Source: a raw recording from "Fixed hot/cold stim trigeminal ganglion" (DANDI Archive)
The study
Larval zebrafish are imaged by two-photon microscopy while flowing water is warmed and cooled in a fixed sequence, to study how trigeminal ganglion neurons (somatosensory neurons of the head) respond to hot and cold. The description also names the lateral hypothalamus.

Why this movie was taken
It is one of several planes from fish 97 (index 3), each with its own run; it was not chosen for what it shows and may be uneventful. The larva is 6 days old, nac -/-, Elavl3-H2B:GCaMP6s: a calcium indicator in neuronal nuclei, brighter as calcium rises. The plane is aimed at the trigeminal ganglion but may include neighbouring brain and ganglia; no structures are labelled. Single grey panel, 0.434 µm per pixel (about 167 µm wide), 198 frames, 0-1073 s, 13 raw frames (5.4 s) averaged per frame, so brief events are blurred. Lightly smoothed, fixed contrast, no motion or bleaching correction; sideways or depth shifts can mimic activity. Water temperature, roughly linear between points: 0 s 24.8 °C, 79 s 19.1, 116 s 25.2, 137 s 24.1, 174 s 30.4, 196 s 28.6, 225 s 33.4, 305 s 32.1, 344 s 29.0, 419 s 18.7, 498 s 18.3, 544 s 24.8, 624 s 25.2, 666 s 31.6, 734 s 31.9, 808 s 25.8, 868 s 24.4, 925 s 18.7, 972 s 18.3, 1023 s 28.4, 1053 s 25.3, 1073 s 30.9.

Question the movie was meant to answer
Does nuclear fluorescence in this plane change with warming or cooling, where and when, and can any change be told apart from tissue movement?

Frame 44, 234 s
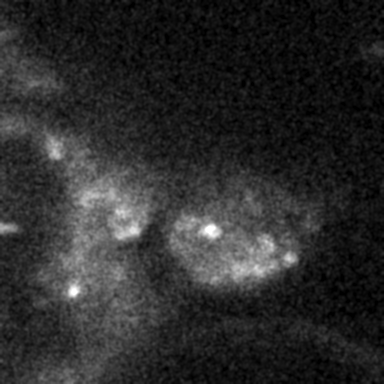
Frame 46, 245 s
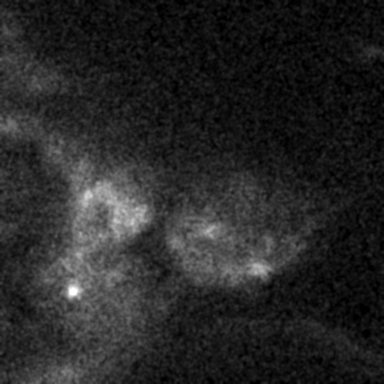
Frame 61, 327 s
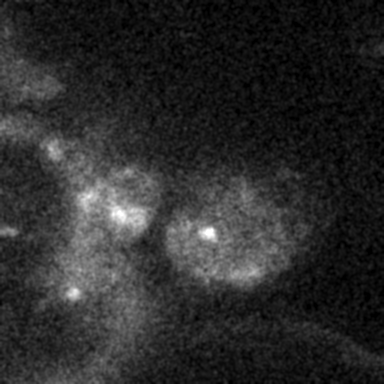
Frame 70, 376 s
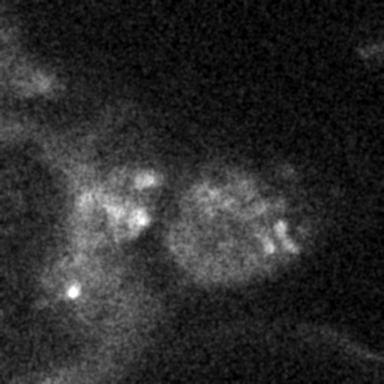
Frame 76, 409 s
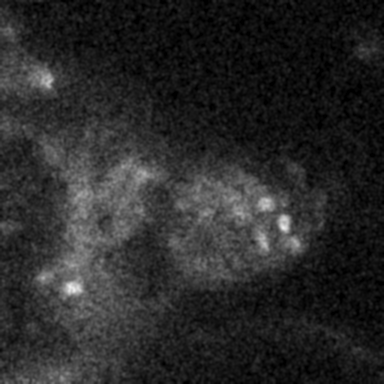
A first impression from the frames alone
Lobe warm cells behave like a slow heat integrator: delayed onset, and decline timed from the end of heat rather than from one temperature. Seen and noted: these cells rise gradually from about 218 s in the hotter episode and from about 700 s in the milder one. They stay bright at 365-376 s and at 795-822 s, when the water is no longer hot, then fade from about 386 s and from about 806 s. From the supplied temperatures, fading starts near 23 °C the first time and near 26 °C the second, but about 50-55 s after the water falls below 30 °C both times. Onset after 30 °C is crossed upward is about 14 s in the hotter episode and about 44 s in the milder one. Nuclear GCaMP decay lasts seconds, and the central ganglion nucleus, with the same reporter, goes dark within about 20 s in the first cooling, so the sensor alone is unlikely to explain the delay. Inference: persistent firing, a slow modulatory or stress input, or deep-tissue heat sensing with thermal lag. A persistent heat state in a structure next to the somatosensory ganglion is not covered by the background.

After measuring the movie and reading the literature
Slow heat-following cells beside the trigeminal ganglion
In one young zebrafish, a small spot next to the main face-sensing ganglion brightened slowly in warm water and, in four of four recordings, stayed bright about a minute into cooling, while most heat cells in the ganglion itself followed the water faster.

What is missing comes first. Only two long heat episodes exist, so integration, a plain delay and slow calcium clearance cannot be fully separated; the lobe is unidentified; single cells are blurred in depth; and the one other testable fish lacked the strong effect.

Within fish 97 the late fade is real. The main-plane lobe core falls to half at 387 s (22.5 °C) and 833 s (25.2 °C), 52 and 67 s after water drops below 30 °C, and at this spot the delay exceeded 50 s in 8 of 8 plane-episodes. It is not one constant delay, since the second, slower cooling gives longer ones (67-94 against 52-72 s). Nor does the rise wait until 218 s: two of three nuclei start at 174-191 s, on the first warm bump.

A leaky average of temperature (about 75 s) passed through a threshold near 28-29 °C explains 96% of variance, and each episode predicts the other (0.96 and 0.93). A pure delay is close (0.92); a static threshold is poor (0.40); hysteresis fails one transfer. A separate end-of-heat timer is therefore unnecessary.

The lag is mostly local. Across four planes, 12 of 12 selected lobe regions fit 75-140 s and 12 of 12 ganglion warm regions fit under 75 s. But only 7 of 12 lobe regions show the long delay in both episodes, only 5 of 12 ganglion fits are good, and one ganglion region fades late. Five of five sampled cold regions in the lobe fit 0-45 s. Together with a published 2.1 s decay for this sensor, this makes sensor lag or slow tissue warming unlikely as sole causes.

Movement contributes but does not suffice. Motion terms alone explain 71-79% in the main plane, and landmarks explain about half in planes 0 and 1. Yet at matched landmark depth the core is about 1.0 times baseline in neutral or cool frames and 3.0-3.4 times in hot ones, and the largest depth excursion goes with a dim core. Frame averaging adds only seconds. Blur could sum cells switching at different times into one slow signal, so a slow group is shown, not a slow cell.

In fish 60, four medial warm regions fit 20-30 s with delays of 15-76 s, and a slow region lies in its ganglion, so slowness is neither equally strong nor exclusive to the lobe.

The nearest opened zebrafish paper reports transient heat calcium, mainly in skin. Key heat-circuit papers were unavailable, and from memory slow heat cells are already described in hindbrain. The place and the local contrast may be new. Heat pulses of varied length in several atlas-mapped fish would decide.

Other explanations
1) Tissue motion or depth shift (about 0.12). FOR: real movement, z peak at 425 s; motion regressors alone reach R2 0.71-0.79 in the lobe; whole-frame x-shift fits tau 90 s, r -0.86; x-shift over the ganglion has slow best fits (tau 110, r -0.39 main; tau 180, r -0.49 plane 2); far landmarks alone give R2 0.43 and 0.56 in planes 1 and 0. AGAINST: at equal landmark depth (main plane only; hot n=3, 16, 7) lobe is 0.99-1.11 x baseline in neutral/cool frames and 3.0-3.4 x in hot ones; z peak coincides with 0.82 x; ganglion-window y-shift is fast (tau 10-20 s in all four planes); far landmarks give R2 0.27 in main and 0.07 in plane 2, rising to 0.96 and 0.81 with the slow term.
2) Slow sensor alone (about 0.05): H2B-GCaMP6s modelled with 2.1 s decay (PMC7694941). Cell-specific slow calcium clearance: about 0.1, untested.
3) Deep-tissue heat lag (about 0.05): cold regions about 18 µm away in the same lobe are faster, though the main-plane one is weakly constrained (R2 about 0.5 from tau 0 to 60).
4) Hysteresis or inhibition by cold cells (about 0.08): R2 0.91 within sample, fails one transfer (-0.32).
5) Static threshold: R2 0.40, rejected.

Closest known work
NEAREST OPENED: PMC8197303, heat calcium in whole zebrafish larvae: peaks at 30 s and nears baseline by 120 s. Same: larval zebrafish, GCaMP6s, heat. Differs: mainly skin cells, transient. Left as new: a warm signal persisting about a minute into cooling beside the trigeminal ganglion.
PMC10624821 (opened), Drosophila: non-adapting 'thermometer' and transient rate-coding second-order cells. Same: varied temporal coding of temperature. Differs: fly; no minute-scale tail in the passages read.
PMC7694941 (opened): sensor kinetics only.
PMC13121368 (opened): only cites that the preoptic area serves homeostatic temperature navigation.
PMC10849091 (Palieri 2024, that preoptic/habenula study): not available, so overlap unchecked.
From memory only: Haesemeyer-type larval zebrafish work describes fast and slow heat-ON hindbrain cells; two guessed ids were unavailable. A lead that the kind may be known.

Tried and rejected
Fixed delay, static threshold and hysteresis were compared with leaky models. Motion was tested by a landmark depth index, matched frames (smallest hot-minus-matched difference 1.19, 0.40, 0.21, 0.17 dF/F0 in planes 3 to 0), far-landmark prediction and depth bins. A landmark mask near the lobe predicted it well (r 0.87), falling to r 0.52 with a far mask; part of the first value may be lobe glow.
Could processing make it? Averaging over 5.4 s and later smoothing of about one frame add seconds, not 75 s. Blur matters more: the region may sum several cells switching at different times, giving a slow group signal without any slow cell. Clipping is 3.2% or less and can flatten peaks. No time excerpting: all 198 frames used. Region selection by warm response favours the finding.
Fish 45 dropped for motion. One script failed and was rerun. An earlier draft gave fish 60 delays as 37-76 s; the full range is 15-76 s.

